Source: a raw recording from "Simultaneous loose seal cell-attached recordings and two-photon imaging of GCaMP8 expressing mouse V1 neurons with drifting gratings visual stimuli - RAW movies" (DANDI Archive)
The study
Layer 2/3 neurons of mouse primary visual cortex were made to express a jGCaMP8 calcium sensor by AAV (synapsin promoter). In lightly anaesthetised mice, cell bodies and neuropil were imaged while a loose-seal pipette recorded action potentials from one neuron in the field. The collection was made to test how quickly and reliably the sensors' fluorescence reports action potentials.

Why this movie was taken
It is one of many such recordings, not selected for its content. Sensor jGCaMP8m (brighter when calcium rises); depth about 155 µm. Top panel: fluorescence, fixed contrast. Bottom: dF/F of the same field against each pixel's 25th percentile in this clip, -11.7% (black) to +79.5% (white). The recorded putative pyramidal neuron is about 48% from the left and 23% from the top of each panel. Pixels 0.42 µm. Acquired at 122 Hz, 20 raw frames averaged per frame (about 0.16 s); 201 frames, 0-32.8 s, the end of a longer recording. Smoothed; no motion or bleaching correction. Full-field gratings (0.05 cycles/degree, 1 Hz), shown to the opposite eye: 135° 0-0.9 s (already running), 45° 2.9-4.9, 45° 6.9-8.9, 90° 10.9-12.9, 360° 14.9-16.9, 135° 18.9-20.9, 315° 22.9-24.9, 360° 26.9-28.9, 90° 30.9-32.8 s.

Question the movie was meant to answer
Does fluorescence change in the recorded neuron, other cells or neuropil, when and where, and how does any change relate to the gratings and to the recorded neuron's firing?

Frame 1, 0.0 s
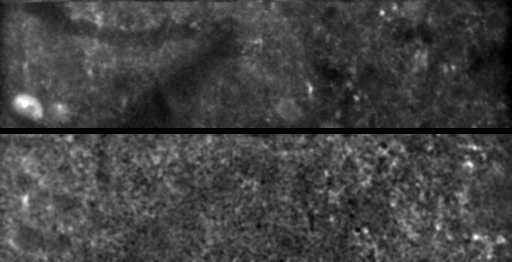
This is layer 2/3 of visual cortex, where pyramidal cells and interneurons sit in a dense felt of dendrites, axons and synapses. When a neuron fires, voltage-gated channels let calcium in, jGCaMP8m binds it and brightens within tens of milliseconds, and the signal fades as calcium is pumped out; in spines, NMDA receptors can add calcium without a somatic spike. Many mouse V1 neurons prefer particular orientations or directions, so the changing gratings should recruit different cells and processes, while the pipette gives one neuron's true spike times for comparison.

A 135° grating is already running, and calcium is raised across the neuropil, about 14% above its low-activity level. This fits summed visual drive in many fine processes, though a single frame cannot show it. The brightest soma and its dimmer neighbour sit about as far above their own baselines, so the brightness of the first mainly reflects high sensor expression or resting calcium. The recorded neuron is hard to tell from the surrounding neuropil, shows no transient, and the pipette records no spike. Calcium stands out further in a short process beside the bright soma and in puncta on the far side of the field, possibly dendrites or boutons. The dark branching band is probably a blood vessel, which contains no sensor.

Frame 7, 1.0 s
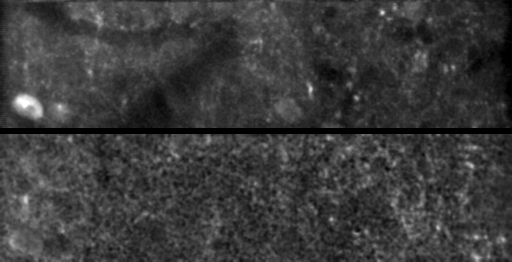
The 135° grating keeps calcium raised throughout the neuropil, by roughly 10-14%, and brief local transients pass through several small processes on top of it. At 0.2 s two compact spots flare, one at the upper edge just beyond the recorded neuron and one on the opposite side of the vessel. As they fade, three more peak at 0.3 s in the neuropil beyond the recorded neuron, the largest having begun to rise one frame earlier. Nearly all are close to their surroundings by 0.5 s, as fast unbinding from jGCaMP8m and calcium clearance would allow. Their few-micrometre size suggests dendritic segments, spine clusters or boutons, driven by synaptic input or by spikes in cells elsewhere.

The short process beside the bright soma behaves differently: it dims by 0.3 s and brightens again from 0.7 s, so its drive may wax and wane with the 1 Hz drift, although one cycle cannot show that. The far-side puncta stay active for most of the grating, which fits sustained input better than single spikes.

The recorded neuron shows no transient and fires no spikes. The bright soma climbs to about 20% as its neighbour dims; calcium or a small focus shift could explain this.

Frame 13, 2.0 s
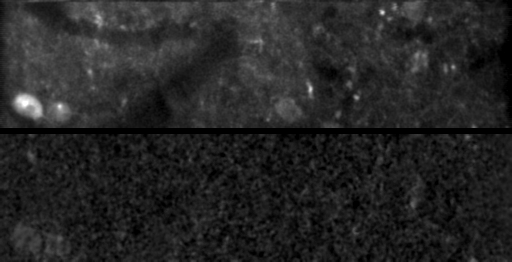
Neuropil calcium falls just after the 135° grating ends: the diffuse signal seen across the field at 1.0 s is half gone about 0.3 s after offset and near rest by 1.3 s. Summed visually driven activity in many axons and dendrites could explain it, and the lag is longer than a simple loss of screen light would give, but one trial cannot exclude coincidence or brain movement.

Isolated processes then light up during the blank period. The compact process at the upper edge that was active at 0.2 s flares again at 1.5 s and dims by 1.6 s, when several separate ones peak on both sides of the vessel. Most fade within one or two frames. With no grating present, these are probably spontaneous inputs or spikes, though late offset responses remain possible.

The recorded neuron shows no transient and fires no spikes. The bright soma decays slowly, from about 20% at the end of the grating to 8% by 2.0 s, outlasting the neuropil around it. Its neighbour flickers up to about 7% at 2.0 s. Both changes are too weak to assign to firing.

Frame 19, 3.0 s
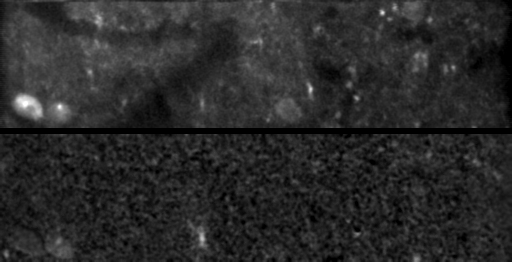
Single processes keep switching on one at a time while the wider neuropil stays near rest. After a quiet stretch from 2.1 to 2.5 s, a thin elongated process near the bright soma's side of the field brightens at 2.6 s, and a compact spot on the far side flares at 2.8 s. Both dim within a frame, and both precede the 45° grating, so they probably reflect spontaneous input or spikes.

At 3.0 s a short process with side branches lights up just beyond the vessel, at a site that also flared in the blank at 1.6 s. Its shape suggests a dendritic segment with calcium entering along its length, through a back-propagating spike or clustered synaptic input. The grating has only just begun and the site has fired without one, so spontaneous activity is the likelier cause.

The recorded neuron shows no transient and fires no spikes. The bright soma keeps fading while its neighbour rises from baseline at 2.6 s to about 14% at 3.0 s, before the surrounding neuropil moves. The field shifts sideways by less than about 0.1 µm here, so this is probably weak calcium entry, though a focus change remains possible. The persistent crescent beside one bright punctum does suggest small local displacement.

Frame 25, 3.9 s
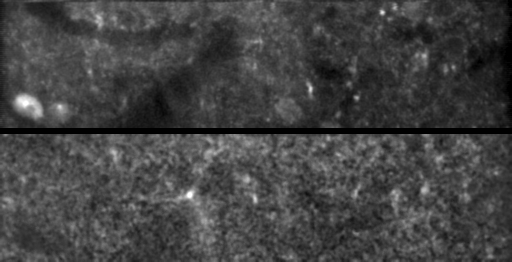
The 45° grating appears to recruit the local network: neuropil calcium, near rest at 3.0 s, begins rising at 3.1 s, reaches half its plateau about 0.2 s after onset, and stays raised across much of the field. Summed synaptic and spike-driven calcium in many fine processes would explain this delay. A rise with a second grating strengthens the case for visual drive noted after the 135° one. Raw fluorescence grows more in bright neuropil than in the dim vessel, whereas screen light leaking evenly into the detector would add the same amount everywhere, so leak alone cannot explain it. In mouse V1, neuropil responses to gratings are known to be more reliable than those of neighbouring somata [PMC5519560].

A soma on the far right shows the first convincing cell-body transient, a ring appearing at 3.4 s, peaking at 3.6 s and fading by 3.8 s. The ring fits sensor excluded from the nucleus, probably reporting a brief burst. A thin process nearby stays active longer. At 3.9 s a spot at the vessel flares with fine branches converging on it, perhaps a dendritic branch point.

The recorded neuron shows no transient and fires no spikes. The bright soma and its neighbour stay only slightly raised, so they look dark as the neuropil brightens around them.

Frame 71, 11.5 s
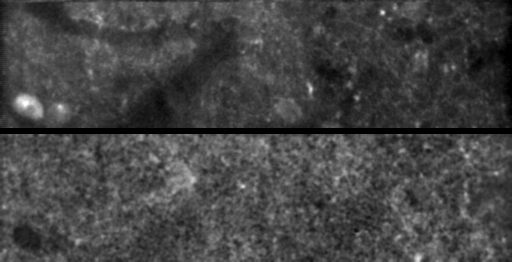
The recorded neuron gives its first calcium transients, both in the blank before the 90° grating. After two spikes at 9.2 s its soma rises faintly, about 10% above the neuropil, as a dim ring. After three spikes at 10.4 s it brightens by about 20% at 10.5 s, with a thin process below it, and is back near baseline by 11.0 s. The process probably carries back-propagating spikes into a dendrite. Another soma left of the vessel and several processes are active in the same frame, so a small group may share input while surrounding neuropil stays quiet. One further spike at 11.5 s, under 90°, is lost in the rising neuropil.

Neuropil calcium follows the gratings again: raised during both 45° gratings, lowest between them and near 10 s, and broadly raised at 11.5 s. A compact process beyond the recorded neuron flares late in the first 45° grating and past its offset, at 4.5-5.4 s. The far-right soma of 3.6 s fires again at 7.7 and 8.7 s, so it responded about 0.7-0.8 s into both 45° gratings and again one drift cycle later, hinting at phase-locked drive. Under 90°, a punctum at the vessel flares at 11.0-11.2 s and a soma-sized patch between the vessel branches brightens at 11.5 s.

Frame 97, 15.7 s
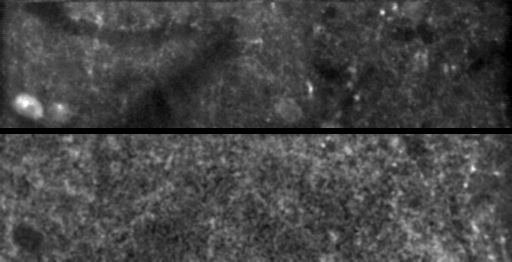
The recorded neuron fires its strongest bursts of the interval, again in a blank period. It is near rest at 13.8 s; eight spikes at 13.9-14.1 s drive its calcium up by about 70% at 14.1 s, it falls to a third of that by 14.4 s, and five more spikes at 14.6-14.9 s raise it to a second peak at 14.6 s. It then decays to the level of the neuropil by about 15.7 s. Two bursts, not one slow event, therefore explain the long signal, and more spikes give more fluorescence. At 14.3 s several compact processes are also bright while diffuse neuropil stays low, suggesting sparse spontaneous co-activation rather than a field-wide event.

Neuropil calcium again tracks the gratings: raised through 90°, low by 13.6 s and broadly raised at 15.7 s. During 90° a soma between the vessel branches fires at 11.6 s and more weakly at 12.5 s, and a punctum beside the vessel flares at 12.1 and 13.0 s. Intervals of 0.8-0.9 s suggest drive paced by the 1 Hz drift. A row of far-right puncta along a thin process stays active through 90° and fades soon after offset, so it too is a candidate for visual drive.

A far-right soma shows a cytoplasmic ring with a process at 15.1 s, about 0.2 s after 360° onset, so visual drive or coincidence is possible.

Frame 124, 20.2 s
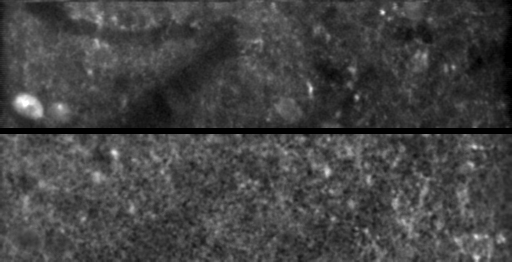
The visual input again raises calcium throughout the neuropil, and between gratings the tissue falls back to sparse local activity. The diffuse signal is high during the 360° grating, gone at 17.2 s (about 0.3 s after offset), low through the blank and raised again by 19.4 s under 135°, strengthening the case for visual drive. At 16.1 s a far-side soma near the upper edge fires strongly, about 50% above the neuropil, and is fading within two frames. A soma at the lower edge stays moderately raised through the rest of 360°. A thin branched process on the far right is active late in this grating, at 16.4 s, suggesting calcium along a dendrite or axon.

In the blank, several compact processes light up at 18.0 s. At 18.7 s two sites remain active, and one has gained an adjacent active partner, so separate dendrites may share spontaneous input. A soma left of the vessel brightens from 18.5 s, with a process beneath it at 18.7 s, and peaks at 19.0 s; since it began before the 135° onset, its firing was probably spontaneous.

The recorded neuron returns to neuropil level and fires no spikes. The bright soma climbs to about 24% by 19.7 s while the field shifts by under 0.1 µm, so calcium is likelier than sideways movement. The process beside it flares at 19.7 s.

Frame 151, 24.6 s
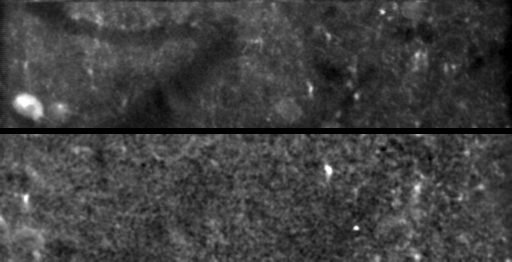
The brightest soma probably fires. Its calcium rises in distinct steps under 135°, to about 30% at 20.3 s and again at 21.0-21.2 s, decays to 7-8% by 22.5 s, then climbs under 315° to a peak near 44% at 23.9 s, with a near-complete cytoplasmic ring and a process leaving the cell. The tissue shifts by only about 0.1 µm in this period and these steps are faster than the slow drift, so calcium entry is favoured, though a focus change may still contribute. It is fading by 24.6 s.

The short process beside this soma flares at 20.8 s under 135° and at 23.6 and 24.6 s under 315°, quiet between the gratings. It thus responds to both directions along one axis, with peaks about 1 s apart, as expected of input modulated by the 1 Hz drift. A compact process beyond the recorded neuron is also active under both.

Diffuse neuropil calcium again follows visual input: still up just after 135° offset, low through the blank, and raised by 23.4 s under 315°. In the blank, a process and then a soma left of the vessel, and a far-right pair of puncta, are active, probably spontaneously. A far-right soma forms a ring at 23.1-23.3 s, soon after 315° onset.

The recorded neuron fires single spikes at 20.3, 24.0 and 24.6 s; its soma rises faintly at most, close to the noise. A punctum bright throughout 21.6 to 24.6 s suggests local movement or sustained calcium.

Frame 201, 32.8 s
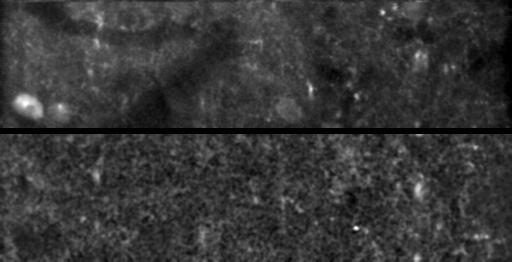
Between gratings the diffuse input falls away and a few cells fire sparsely. Neuropil calcium is raised through 360°, lowest at 30.3 s and climbing again under 90° from 31.2 s, strongest on the far side. The vessel region dims and recovers too, in proportion to its own low brightness, which fits fluorescence scattered in from surrounding neuropil, though a small light contribution is not excluded.

Under 360°, the compact process beyond the recorded neuron flares at 27.9 and 28.7 s, and the lower-edge soma stays raised, as in the earlier 360° grating. In the blanks, a soma left of the vessel is active at 26.4-26.7 s, and another soma flares to about 75% at 29.5 s and fades within about 0.7 s, probably after a burst. That cell lies about 18 µm below the recorded neuron, which is silent after 24.6 s and shows no transient. Different processes follow: two aligned segments left of the vessel at 29.8 s, perhaps one dendrite, then others at 30.8 s.

Under 90°, the vessel-side punctum flares at 31.2 and 32.0 s and the soma between the vessel branches at 31.5 s; both were also active under 90° earlier, which points to orientation-selective drive. The far-right row of puncta is active again at 32.3 and 32.8 s, perhaps boutons along one axon. The long-lived punctum never fades, favouring a local change of position or focus over spikes, and the bright soma is back near baseline.

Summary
Layer 2/3 neurons and their processes admit calcium when they fire or receive synaptic input, and jGCaMP8m reports it. Here two kinds of activity alternated. Diffuse neuropil calcium rose with every grating by about 12-17% over the blanks, reaching half its plateau 0.2-0.3 s after each onset and falling after each offset. Summed activity in many axons and dendrites, driven by vision, probably explains this.

Against that background, individual processes and somata lit up briefly. Some did so under gratings, including somata at 3.6, 11.6, 16.1 and 23.3 s. Others did so in blanks, including processes at 1.5 s and somata at 18.5-19.0 and 29.5 s, probably from spontaneous input or spikes. Most signals in fine processes faded within one to three frames. The recorded neuron was one of the cells active mainly in blanks. The brightest soma probably fired under 135° and 315°. Sideways drift stayed below about 0.2 µm, but one persistent punctum changed through local movement or focus.

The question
Largely answered. Neuropil changes follow the gratings at all orientations shown. The delayed rise, and a gain about two or more times larger in neuropil than in the dim vessel, rule out even stray light as the whole cause; a small contribution is not excluded.

Other cells and processes change both during gratings and in blanks, and several repeat with one orientation.

The recorded neuron's fluorescence follows its spikes: about 10% above neuropil after two spikes (9.2 s), 20% after three (10.4 s), 70% after eight (13.9-14.1 s), and a second peak after five more (14.6-14.9 s). Single spikes at 11.5, 20.3, 24.0 and 24.6 s, all during gratings, gave no clear transient at this frame averaging. Eighteen of its 22 spikes fell in blanks around the 90° grating, so the movie gives no evidence that gratings drove its firing.

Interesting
1. Several structures combine orientation preference with peaks about 1 s apart. The process beside the bright soma is active only under 135° (0-1.0, 19.7, 20.8 s) and 315° (23.6, 24.6 s). A punctum at the vessel flares only under 90° (11.2, 12.1, 13.0, 31.2, 32.0 s), as does a soma between the vessel branches (11.6, 12.5, 31.5 s). A compact process beyond the recorded neuron prefers 315° and the later 360°, with less consistent responses. Locking to the 1 Hz drift, as in phase-sensitive simple cells, would explain the spacing. Confidence is high for the events, moderate for tuning and locking. Test with many repeats and several temporal frequencies.

2. Neuropil calcium takes 0.15-0.35 s to fall by half after most gratings, about the same lag as at onset, so visual latency and sensor decay may suffice. After the second 45° and second 360° gratings it takes 0.6-0.7 s, which could reflect persistent or spontaneous activity. Confidence is moderate. Test with varied grating durations and simultaneous field-potential recording.

3. The bright soma stays nearly flat under most 45°, 90° and 360° gratings, and looks dark only because neuropil brightens around it; it rises under 135° and 315°, to 44% at 23.9 s. It may be orientation-selective rather than visually suppressed. Confidence is low to moderate, since slow drift coincides. Test with volumetric motion correction, neuropil subtraction and targeted recording.

